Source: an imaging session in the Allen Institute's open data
# A guessing mouse turns up its own visual cortex every few seconds

The mouse in this session was supposed to watch a striped pattern and lick when the stripes turned. Mostly it guessed. About every three seconds it rocked its wheel and tried the spout, and with nearly every try its primary visual cortex surged, although nothing on the screen had moved. Averaged over all neurons, a guess produced more activity than a real change that the mouse ignored.

Premature licks also postponed the next change, so the mouse left single images standing for as long as 106 seconds. That accident shows what a cortex does with a picture that will not go away. It keeps representing the picture, while its overall activity follows the animal's behaviour: up with a guess, down during a drink, and pulsing nearly four times a second during rest. All measurements here come from one hour in one mouse.

## The circuit and the task

Primary visual cortex (V1) receives the retinal image through the thalamus, and its neurons prefer edges of particular orientations and positions. Layers 2 and 3 pass the result to other areas. Above them lies layer 1, where a few inhibitory cells sit among axons arriving from distant parts of the brain.

This four-month-old male carried a fast calcium indicator, jGCaMP8s, concentrated in cell bodies and expressed in excitatory and inhibitory neurons alike. A two-photon microscope followed 1,643 neurons at eight depths from 41 to 319 µm, in a column 400 µm wide, 9.5 times a second. Activity is given as percent fluorescence above baseline, and differences as percentage points.

The mouse was at the first rewarded-response stage of a change-detection task (Garrett et al., 2020, eLife). A stationary grating stayed on the screen, with no blank intervals, and turned by 90 degrees 207 times. A lick within a second of a turn earned water; ten turns came with free water. There were four gratings, two of each orientation. The mouse rarely ran, spending under 2% of the hour above 5 cm/s. No pupil or eye-position measurements were available.

## Most successes were lucky

Of 779 bouts of licking, 694 brought no water. The median pause between bouts lengthened from 2.4 seconds in the first 20 minutes to 3.4 in the second and 6.3 in the last. The share of changes answered, or hit rate, fell alongside it, from 85% to 62% to 14%.

The early score flatters the animal. Of its 78 hits, 18 came from licking that began too soon to be a reaction. The other 60 compare with about 40 expected from its guessing rhythm alone (chance range 30 to 49). The same rhythm accounts for its licks on sham trials without a change, with 6 observed and 6.6 expected. So the mouse did use the stripes, but vision explains only about a quarter of its hits. A plausible reason is that guessing was cheap: it cost only a delay, and a pause of about three seconds was often long enough for a change to arrive.

## A guess recruits more of the cortex than a change

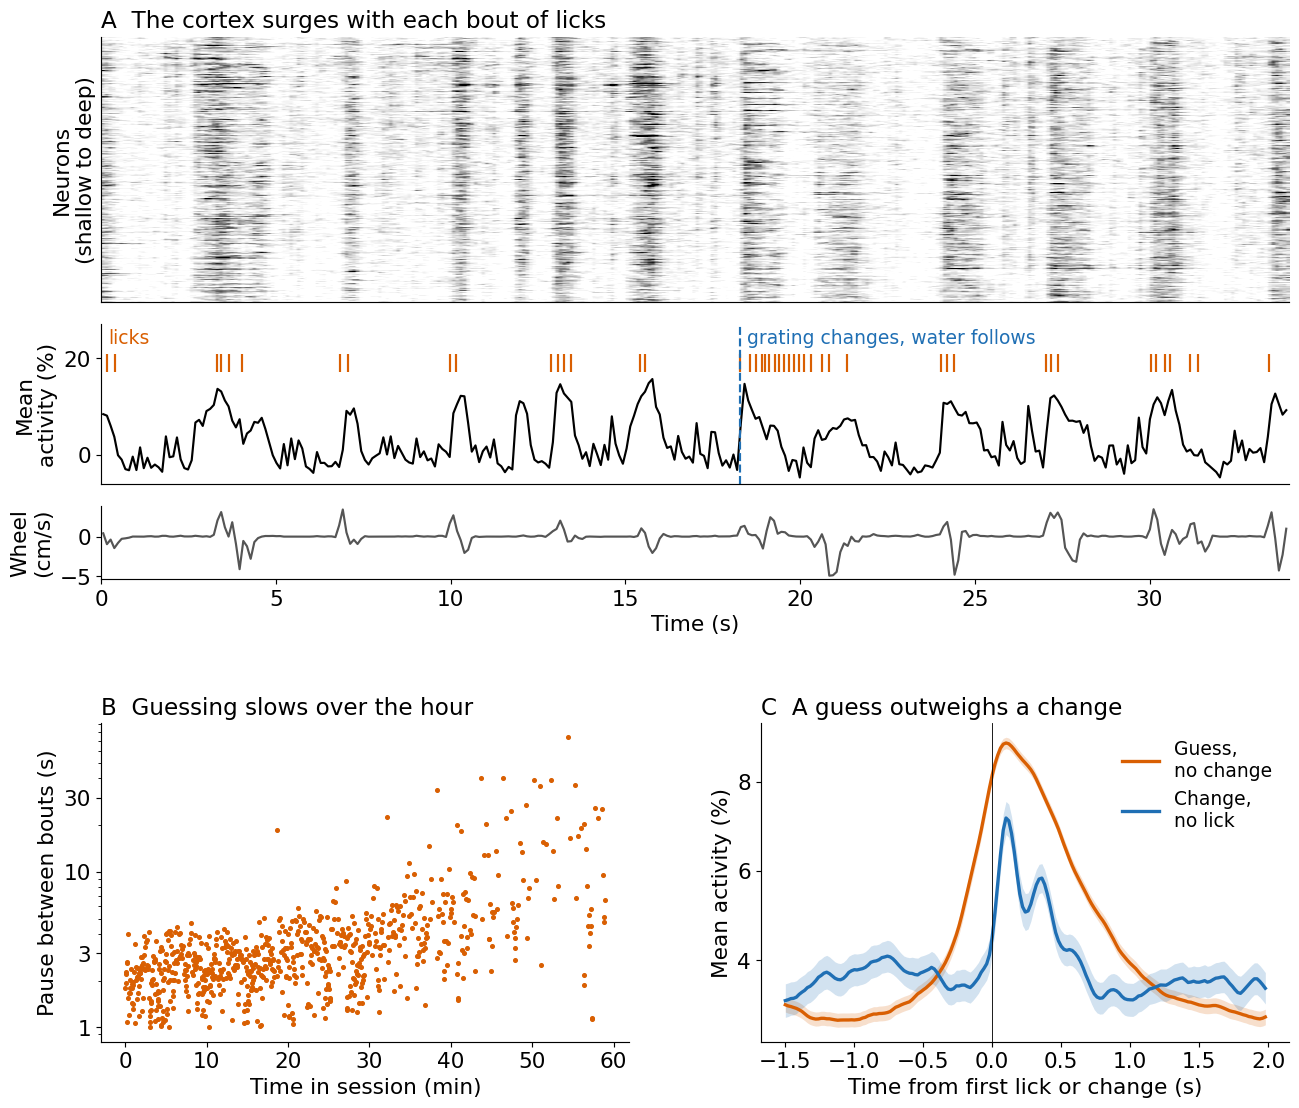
Across 552 guesses well separated from any change, mean activity climbed from 2.8% to a peak of 8.9% (panels A and C above; shaded bands around curves are standard errors). The rise was under way 0.3 seconds before the tongue touched the spout and stayed above half its height for 0.8 seconds. Activity rose on 91% of guesses. Over half a second the increase averaged 5.2 points, against 1.7 for a change that drew no lick. Most such misses came late, but within the last 20 minutes the guess still won, by 3.9 points to 2.1.

The guess won mainly by being broad and long. A missed change made a brief peak of 7 to 8%, and in firing estimated from the fluorescence the two peaks were equal. But a change switched some cells off as it switched others on. In equal samples, mostly from late in the hour, it reliably raised 18% of neurons where a guess raised 57%.

Over all guesses, almost every neuron took part, with 96% showing a reliable increase. Some of that is glow from surrounding tissue. With the glow subtracted in full, a deliberately harsh correction, 76% still rose and only 3% fell. A brain shifting under the microscope should brighten some cells and dim others, so this one-sidedness argues against a motion artefact.

The surge seems to mark the launch of an action, whatever its size. The wheel moved during 89% of guesses and reached half its peak speed at the same moment as the cortex reached half its peak. Yet the 63 guesses that barely moved the wheel raised activity by 4.7 points, much like the 5.0 of the most vigorous ones. Eleven twitches without any lick raised it by 6.2.

Other work offers a route. Frontal axons ending in layer 1 of V1 are active during licking (Broom et al., 2022, Cell Reports), and movement is generally accompanied by stronger thalamic and neuromodulatory drive. This session cannot tell those sources apart, or exclude eye movements that shift the stripes across the retina.

## The standing image hardly fades

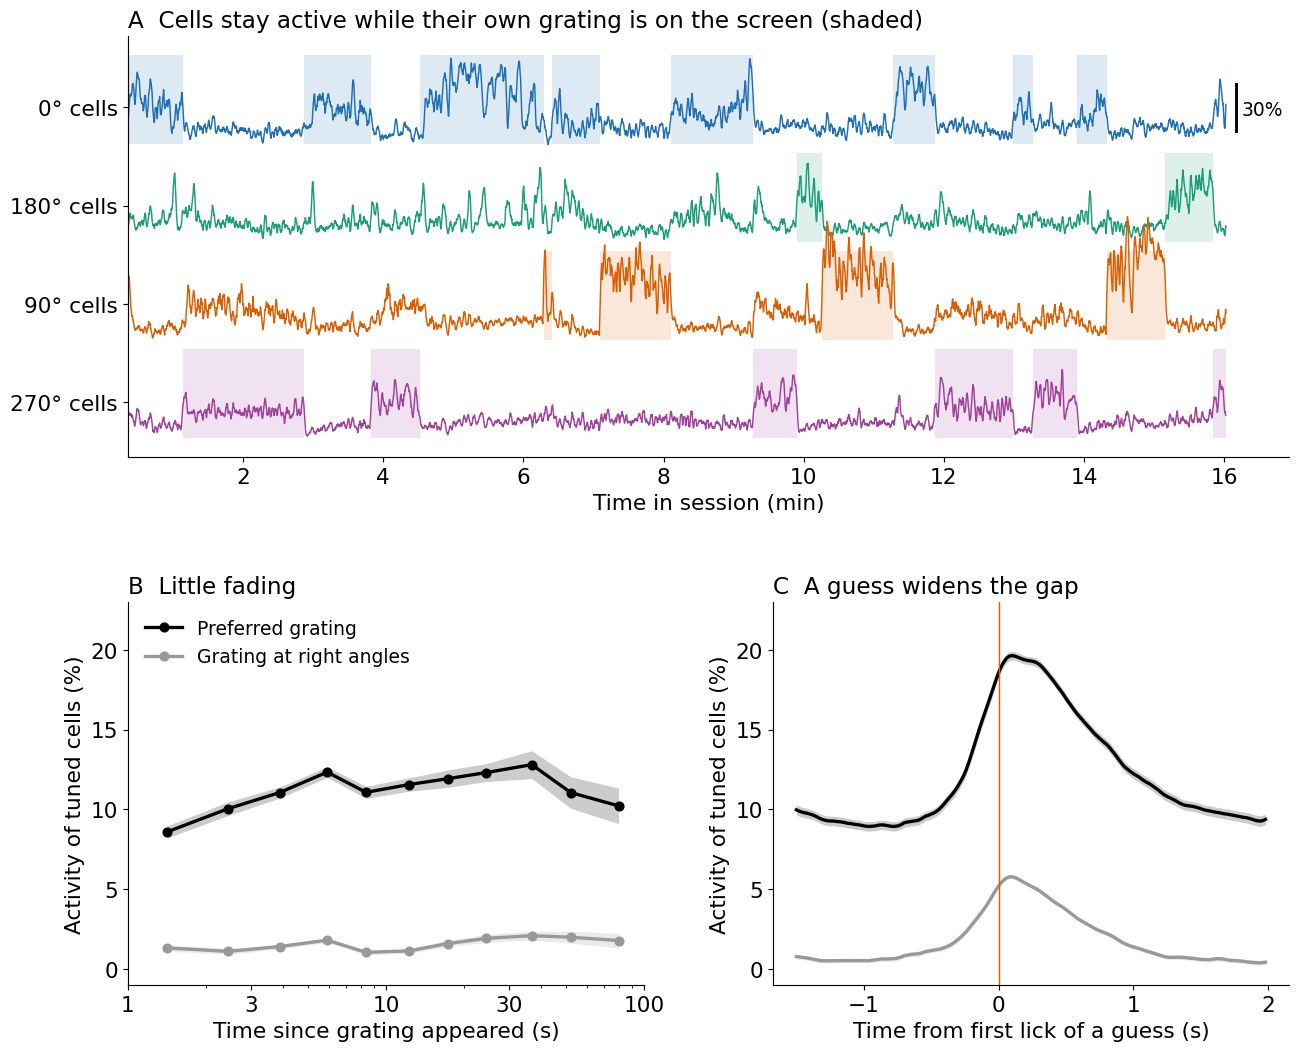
Several seconds after a change, 78% of neurons still distinguished among the four gratings. Most differences were small, and only 19% of neurons varied by more than 10 points. Panel A shows the 20 most selective cells for each grating, chosen from later in the session. They switch on and stay on for as long as their image does.

About 570 clearly tuned neurons held at 11 to 13% from 3 to 45 seconds into their preferred grating, against 1 to 2% for a grating at right angles (panel B; the cells were chosen on separate presentations). For the 18 gratings that lasted at least 40 seconds, this gap was 11.2 points early on and 10.2 points after half a minute. Fading did appear in the ten longest, where the gap had shrunk by a quarter at about 50 seconds.

Once a grating had been up for a couple of seconds, one second of population activity identified its orientation correctly in all 3,058 samples withheld for testing. That included gratings more than a minute old and gratings whose arrival the mouse had ignored. The arrival itself registered too: the pattern of activity in the first half second signalled 92% of missed changes. Few misses can therefore be blamed on a cortex that had lost track of the screen.

The cells also knew more than the task required. Gratings rotated by 180 degrees have the same orientation and presumably differ only in where the light and dark bars fall. Half the neurons told at least one such pair apart. Tuned cells averaged 11.6% for their best grating, 4.6% for its twin and 1.6% for the perpendicular ones. The population identified which of the four was showing 96% of the time, against 25% by chance.

Sensitivity to bar position is the mark of classical simple cells, which have separate regions responsive to light and to dark. A bar resting on the right region could keep driving such a cell. The bars are wide in this protocol, so small eye movements could refresh the retina without scrambling their position. The longest gratings were all punctuated by guesses, which may have helped to sustain them, but shorter stretches needed no body movement. Late in the session, after more than ten seconds without a lick or a wheel movement, the gap was still 8.7 points.

## Each guess amplifies what is already on the screen

The surge was not shared equally (panel C above). When their preferred grating was showing, tuned neurons gained 9.4 points during a guess. When the perpendicular grating was showing, the same neurons gained 4.2. The gap between the two widened by 60%, and the preferred cells gained more in 115 of 123 presentations. With surrounding glow fully subtracted the contrast sharpened, to 7.8 points against 2.5.

An action thus behaves partly like a gain on the visual signal, and the image survives it. The grating could be identified 97% of the time just before a guess and 98% of the time during one. Running is known to raise visual gain in mouse V1 while having little effect on excitatory cells in darkness (Pakan et al., 2016, eLife). Here a similar gain came and went within about a second, hundreds of times. The simplest mechanism is a common excitatory push, which yields more spikes in cells that the image already holds near threshold.

Two rivals remain. The indicator may exaggerate increases in cells that are already active. The eyes may also move with each guess. Head-fixed mice make saccades when they try to turn their heads (Zahler et al., 2021, eLife), and in monkeys most apparent movement signals in visual cortex come from changes in retinal input (Talluri et al., 2023, Nature Neuroscience). The preserved code for bar position argues against large gaze shifts, but small ones could contribute.

## The circuit falls quiet during drinking

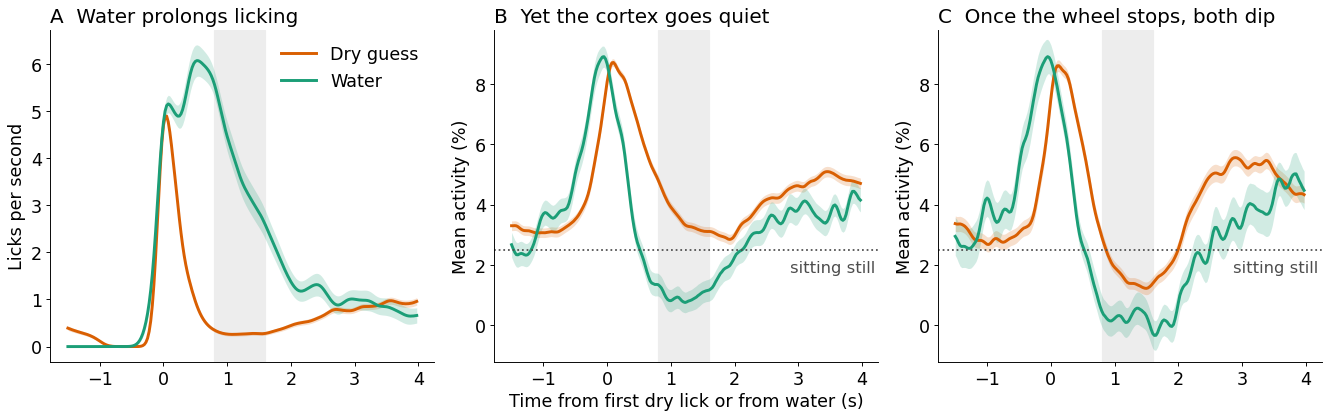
If licking itself drove V1, a reward should drive it hardest. The opposite happened (panels A and B). Between 0.8 and 1.6 seconds after water arrived (grey stripe), the mouse was licking 3.8 times a second, yet mean activity had dropped to 1.0%. It was 3.6% at the same delay after a dry guess, 3.5% after a missed change and 2.5% when the mouse simply sat still. Activity recovered within about another second.

Across 88 rewards, 41% of neurons fell reliably below their earlier level, or 26% under the harsher correction for glow. About 5% rose. The image was not weakened, for the gap between preferred and perpendicular gratings was as wide as at the same delay after a missed change.

Much of the dip does not need water. When the wheel came to rest after a dry guess, activity also sank below the resting level, to 1.6% (panel C). With the wheel similarly still, drinking took it lower, to 0.3%, although that extra drop was not clear in estimated firing. The few dry guesses in which the mouse kept licking stayed near 5%, but they also involved over twice as much wheel movement as drinking did.

A lull thus tends to follow the surge once the body settles, and steady drinking does not prevent it. The frontal axons mentioned above are more active during rewarded than unrewarded licking (Broom et al., 2022), so they cannot explain both surge and dip by simple excitation. One guess is that the drive accompanying an attempt is withdrawn as soon as the attempt ends, leaving cells briefly adapted or inhibited. A narrowing of the eyelids during drinking could deepen the dip.

## At rest, the whole column pulses

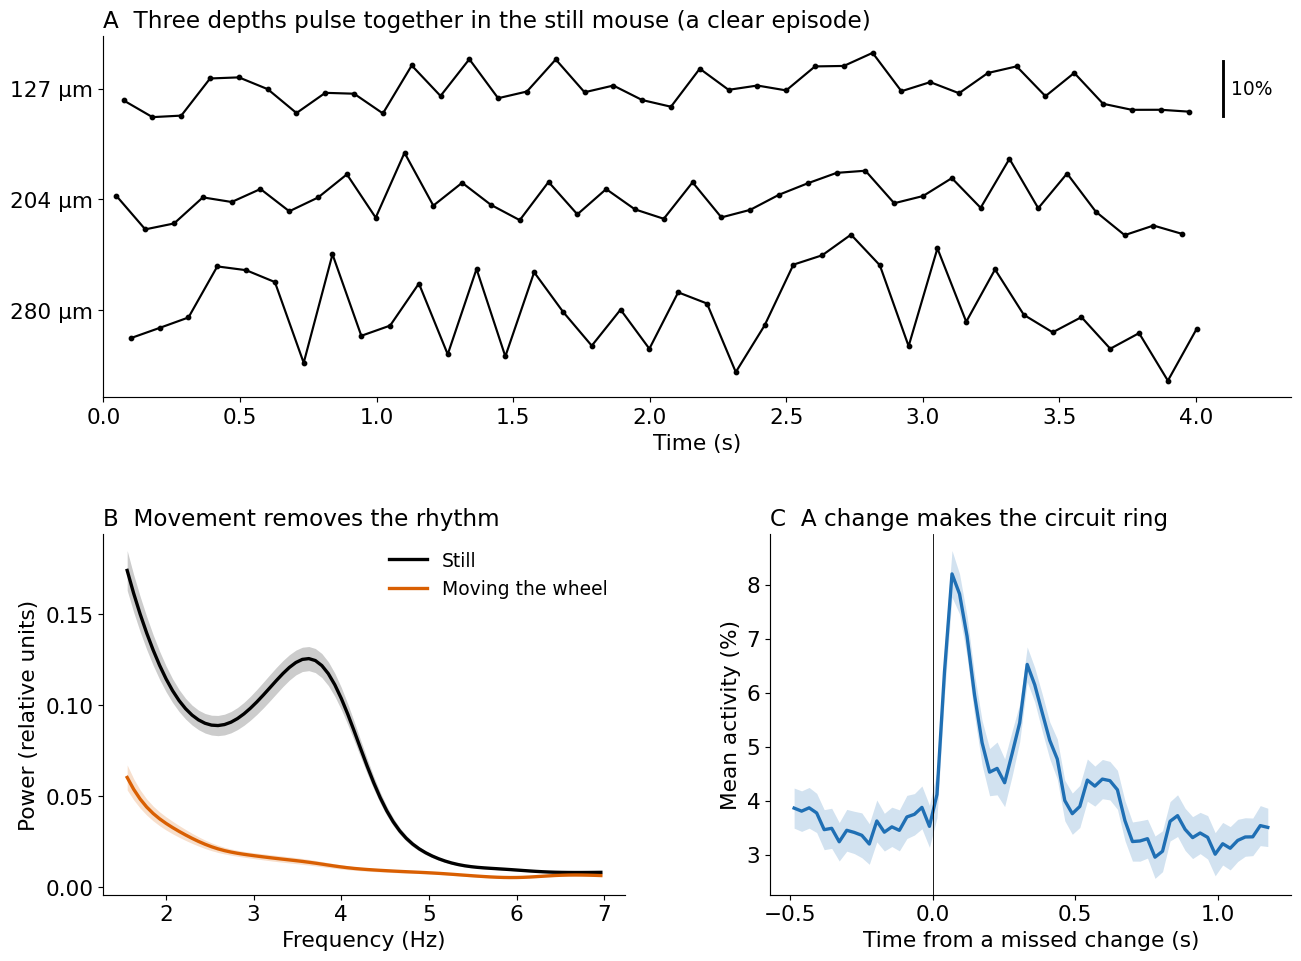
When the mouse sat still, neurons at different depths rose and fell together in short runs at about 3.6 cycles per second (panels A and B). Power between 3 and 4.5 Hz was eight times greater in stillness than during sustained wheel movement. Even with surrounding glow fully subtracted, 69% of neurons followed the rhythm, virtually all on the same half of the cycle. The share rose from about half near the surface to 86% in the deepest plane.

Breathing can have a similar frequency, but vision could evoke a matching oscillation, which points to a neural origin. After changes that drew no lick, the population peaked at about 0.07 seconds, again at 0.33 and more weakly at 0.60 (panel C). The circuit rang at the same frequency at which it idled.

A 3 to 5 Hz oscillation is known from electrical recordings in mouse V1. Visual stimuli can evoke it, and it reduces neurons' responsiveness (Einstein et al., 2017, Journal of Neuroscience). It has been tied to the loop between thalamus and cortex and likened to the human alpha rhythm (Nestvogel and McCormick, 2022, Neuron). That loop is the probable source here.

As the mouse lost interest, quiet stillness grew from 6% of the first 20 minutes to 42% of the last, and the rhythm's power rose by 70%. It is tempting to blame the rhythm for the misses, and overall it was somewhat stronger in the seconds before them. But that difference vanished within the first 40 minutes and within the last 20 taken separately. The rhythm accompanied disengagement without predicting individual failures.

## Layer 1 follows the animal more than the screen

The 45 neurons at 41 µm lay in layer 1 and so were almost certainly inhibitory. Their activity averaged 0.9% in stillness and 6.2% during sustained wheel movement. Twenty-eight of them (62%) tracked the wheel with a correlation above 0.2. Just beneath, at 83 µm, only 8% of cells did so, and the share then climbed with depth to 40% at 319 µm.

A guess raised layer 1 activity by 3.5 points. A missed change, which raised deeper cells by 1.8 points, left it essentially unmoved over the same half second (−0.2). Many of these cells had a faint grating preference, but none reached the 10-point difference seen in a fifth of deeper neurons. That comparison is rough, because fluorescence changes were generally smaller near the surface.

In auditory cortex, most layer 1 neurons belong to a class marked by the gene Ndnf, which gives prolonged inhibition to the upper dendrites of pyramidal cells (Abs et al., 2018, Neuron). If these cells are similar, each action brings extra inhibition to those dendrites just as the cell bodies below become more active. Their molecular identity was not available here.

Across all depths, 17% of neurons showed neither a grating preference nor a detectable response to changes that drew no lick: about 40% of those in the top two planes, and 11% of those below 200 µm. Few were really silent, since 95% of them joined the guessing surge, or about 60% under the harsher correction. Even with that correction, only about 5% of all neurons seemed indifferent to gratings, guesses and water alike.

## Responses adapt quickly, but tire little over the hour

About 130 neurons gave especially strong responses when their preferred grating appeared. They jumped from 1% to 38% within 0.15 seconds, then settled to a plateau of about 15% by three seconds. Fluorescence lingers, so their firing probably settled sooner still. More than 60% of these cells also belonged to the tuned group that held the standing image, usually with the same orientation preference. They made up only about 15% of that group, so most cells that held the image announced its arrival less strongly.

The opening response of the 130 shrank from 42 points in the first 20 minutes to 29 in the last, which looks like fatigue. Two other things changed, however. Responses were larger when a lick accompanied them, and late changes seldom drew one. And with fewer guesses to delay them, changes came sooner, so the median life of a grating fell from 37 seconds to 9. That matters because the response was 43 points after more than 20 seconds of the perpendicular grating, and only 28 after less than ten. The likely cause is slow recovery from adaptation while a cell's own orientation is absent.

With licking and this rest period taken into account, no decline over the hour remained. The sustained gap between preferred and perpendicular gratings slipped from 11.6 to 9.0 points, but it held steady in the pauses between licks, so the slip probably reflects fewer guesses to amplify it. The activity patterns of the first 20 minutes identified the orientation in the last 20 more than 99% of the time.

## What this hour suggests

In this novice, V1 carried a nearly faultless record of the grating while performance collapsed. Much of what varied, from second to second and across the hour, followed the animal's own behaviour, including the visual history that its guessing created. One untested possibility is that this makes early learning harder. A downstream area that merely watched for a rise in V1 activity could be triggered as readily by the mouse's own guesses as by the event it was meant to detect. To solve the task, it would have to register which neurons had become active, or discount the animal's own actions.

